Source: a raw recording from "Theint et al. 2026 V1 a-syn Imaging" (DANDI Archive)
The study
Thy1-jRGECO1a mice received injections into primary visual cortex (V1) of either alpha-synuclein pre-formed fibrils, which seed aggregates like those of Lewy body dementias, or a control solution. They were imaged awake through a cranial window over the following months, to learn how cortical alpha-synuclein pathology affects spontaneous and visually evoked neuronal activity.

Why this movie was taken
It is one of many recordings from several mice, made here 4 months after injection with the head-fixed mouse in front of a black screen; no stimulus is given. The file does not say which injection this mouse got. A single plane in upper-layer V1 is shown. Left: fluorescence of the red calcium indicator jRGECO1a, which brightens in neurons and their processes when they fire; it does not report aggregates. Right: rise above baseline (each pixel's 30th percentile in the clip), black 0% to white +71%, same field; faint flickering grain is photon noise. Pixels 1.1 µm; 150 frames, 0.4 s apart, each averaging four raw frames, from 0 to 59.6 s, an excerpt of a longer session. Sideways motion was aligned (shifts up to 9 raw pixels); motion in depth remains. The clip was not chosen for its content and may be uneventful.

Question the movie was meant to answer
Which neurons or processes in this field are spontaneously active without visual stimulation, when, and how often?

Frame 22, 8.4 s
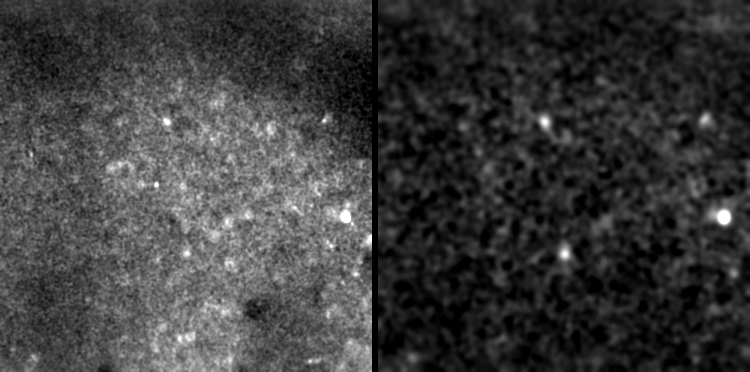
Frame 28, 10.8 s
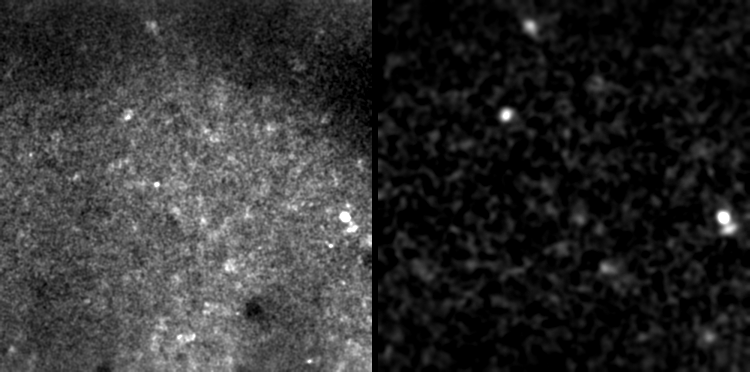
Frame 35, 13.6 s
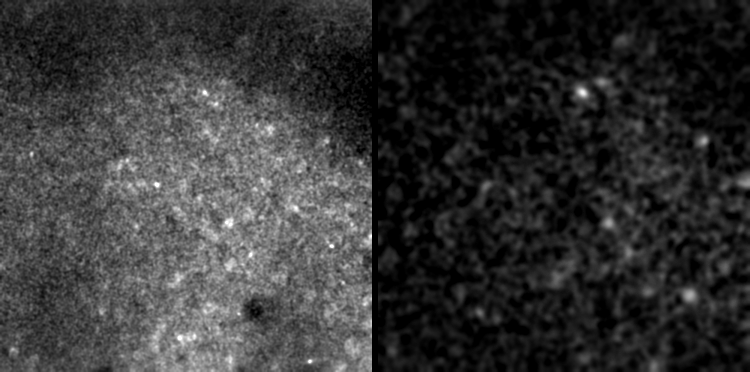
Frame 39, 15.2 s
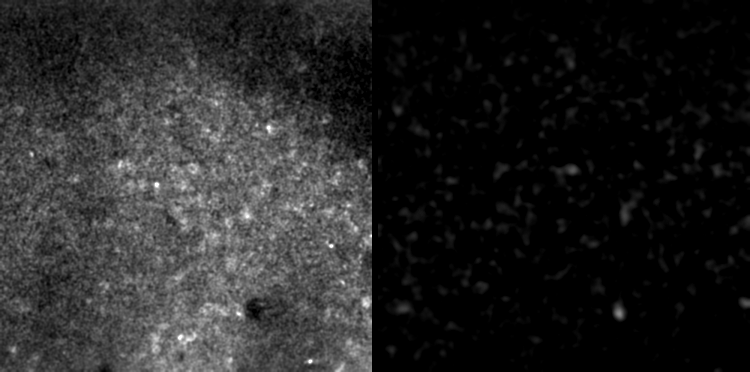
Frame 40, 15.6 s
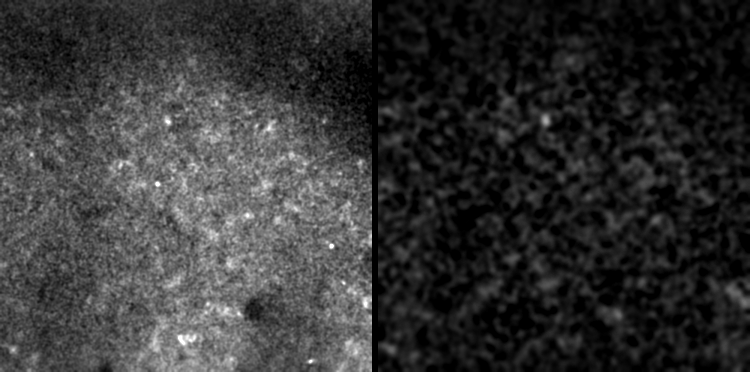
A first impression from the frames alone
Two groups of sites may take turns within the population spells. By position in the close-ups, the marginal body and the lower mid-field site are raised together at 8.4 s and from about 49.2 to 50.8 s. A second set (a broad patch at the soma-like site, the site right of mid-field and the lower right-margin site) is raised together at 10.0 s, exactly when the marginal body dims, then at 48.8 s just before the marginal body's second long signal, and at 59.6 s while it is silent. The marginal body also flashes alone of its group at 57.2 s, between second-set activity at 56.4 and from 57.6 s. Inference: the spells may be alternation between small ensembles, not one shared drive with random timing. There are few switches, membership overlaps at 52.4 s and the lower right-margin site is also faintly raised at 8.4 s. Some switches (10.0, 49.2, 57.2 s) coincide with slight tissue movement, so two groups lying at slightly different depths is a serious rival.

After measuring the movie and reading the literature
Two co-active site groups, but turn-taking unproven
In one minute of resting activity in one awake mouse's visual cortex, two hand-picked sets of sites (two and three sites) tended to light up with their own set, but full-set events were few and their timing gave no evidence that the sets take turns.

The tests of turn-taking came out against it. In this clip the two proposed groups share 3 active frames, no fewer than whole-clip shifts (2.0) or a few seconds of jitter (3.6, P=0.47) would give. Their overall correlation is weakly positive, 0.16; inside the three spells it is +0.37, -0.39 and -0.41, and shifting one group within spells gives as low a pooled value 15% of the time. One null gave P=0.013 for between-group avoidance after regression, but it also broke the groups apart; moving the second group as a whole gives P=0.13, or 0.71 with focus and shift terms only.

What is seen is co-activity. The marginal body and lower mid-field site are both active in 3 of 3 episodes. The soma-like patch, the site right of mid-field and the lower right-margin site are all active in 2 of 7 episodes, at 48.4-48.8 s and 56.4-59.6 s; the other five are single-site. Within-group correlations are 0.48-0.67, and none of 3000 shift nulls reached their mean. Of 43 other sites found blindly, four follow the second group and three the first. Blind clustering gave four clusters, not two.

The reader's times mostly hold. At 10.0 s the first group dips, but the second is weak. At 57.2 s the marginal body is joined by its partner.

Depth movement remains partly open. The field is slightly blurred when the first group is active at 49-52 s, and background pixels carry some information about which group is up. Removing background components weakens the grouping to 0.25, though these may contain neural activity. Explicit focus, shift and brightness terms leave 0.49-0.54, and the dip at 10.0 s is no faster than ordinary offsets. There is no reference stack, and my defocus control was insensitive.

One neuron per group is less likely: corrected correlations are 0.49-0.69, below the 0.92 of sibling tuft branches in V1 (PMC6974354). This is inference.

Processing could contribute. Averaging to 0.4 s can merge successive events, display clipping hides the marginal body's peak, and a 60 s excerpt holds three spells, too few to show a rule.

Co-active clusters exceed the null in 4 of 4 other movies, from three mice, weakly in one; about 8 of 19 cluster pairs avoid each other at zero lag, so no consistent alternation. Several spontaneous ensembles per session are already known in awake V1 (PMC8376248). The source paper could not be opened, and the injection is unknown. This is an ordinary example of known structure; competition, mechanism and pathology are untested.

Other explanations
1. Axial movement swapping two depth layers (about 0.1 as main cause; a minor share likely).
For: background pixels predict A-minus-B (cv r 0.47, null 95% 0.13), reduced to 0.25 by a stricter mask, gone in the upper half, still 0.36 in the lower left. A-minus-B aligns weakly with a blur template (-0.118, null SD 0.041; A alone -0.148). Contrast is 0.946 during A at 49.2-51.6 s (quiet 1.003, SD 0.029) and the blur term is lowest then. The blur term is also negative (-0.115) in the 8-11.2 s episode, though contrast is normal (1.008). Two static puncta dim by 1.7 and 2.1 SD in A frames.
Against: difference images show mainly isolated spots; decoders from opposite parts of the field agree weakly in quiet frames (0.06-0.27; lateral-shift control 0.50-0.72); at 10.0 s static puncta change by about 1.2 SD or less and the marginal body falls to 0.37, as at its ordinary offsets (0.42, 0.50, 0.23); grouping survives the regressions.
The synthetic defocus control moved the decoder only at the largest amplitude, so depth is not excluded.

2. Branches of one neuron (about 0.15 for at least one set, A more than B).
Sibling tuft branches in V1 correlate about 0.92 (PMC6974354). Corrected for split-pixel reliability, A is 0.69 and B 0.49-0.64; pixel smoothing shares noise, so the correction may be too small. Display clipping also lowers A.

3. Competition between ensembles (about 0.08). For: negative r in 2 of 3 spells; after regression the between-group value of -0.08 had P=0.013 against independently shifted sites. That null breaks the groups apart; shifting B as a whole gives P=0.13, and with focus and shift terms only r is +0.03, P=0.71.

4. Selection: five sites were picked from about 51. Blind tests support co-activity, not alternation.

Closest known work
Nearest, PMC8376248 (opened, passages): about 4.6 ensembles per session in spontaneous activity of layer 2/3 in awake mouse V1. Same: several co-active sets without changing stimulus. Differs: GCaMP6, identified cells, weeks of tracking; no turn-taking test in the passages read. Left as new here: only one more example with jRGECO1a at sites of unknown identity.

PMC11015011 (opened, passages): V1 ensembles with activated and specifically inactivated neurons. Differs: stimulus-driven, statistically established.

PMC6974354 (opened, passages): sibling tuft branches co-active at about 0.92; the one-neuron rival.

PMC8643497 (opened, passages): fibril-seeded mice, S1; correlations unchanged when stationary, raised while whisking. Differs: area, no ensemble timing.

PMC5095518 (abstract only): model V1 with competitive groups. PMC7318612 (abstract only): axial movement artefacts.

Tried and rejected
- Regressing out six background principal components cut within-group r to 0.25 and between-group to 0.04. One component correlates 0.65 with A-minus-B. It may be population activity or focus; I preferred explicit focus terms, but this result goes against the grouping.
- Static-image comparison: A against B frames 0.908, below quiet pairs (0.926-0.933), but A-quiet and B-quiet also fell; cannot separate depth from activity.
- Background decoder: insensitive to synthetic defocus.
- Zero-lag troughs between clusters in the main clip: discounted for selection.
- Processing: clipping at the display ceiling reaches 84% of the marginal-body disc, so A heights are lower bounds. Averaging four frames to 0.4 s could merge successive firing into apparent co-activity and hides order below 0.4 s. The 60 s excerpt (600 of 3000 raw frames) gives only three spells, so apparent alternation could come from excerpting. Rigid alignment cannot remove depth motion.
- Not possible here: the whole session, raw 10 Hz frames, a reference z-stack, behaviour.

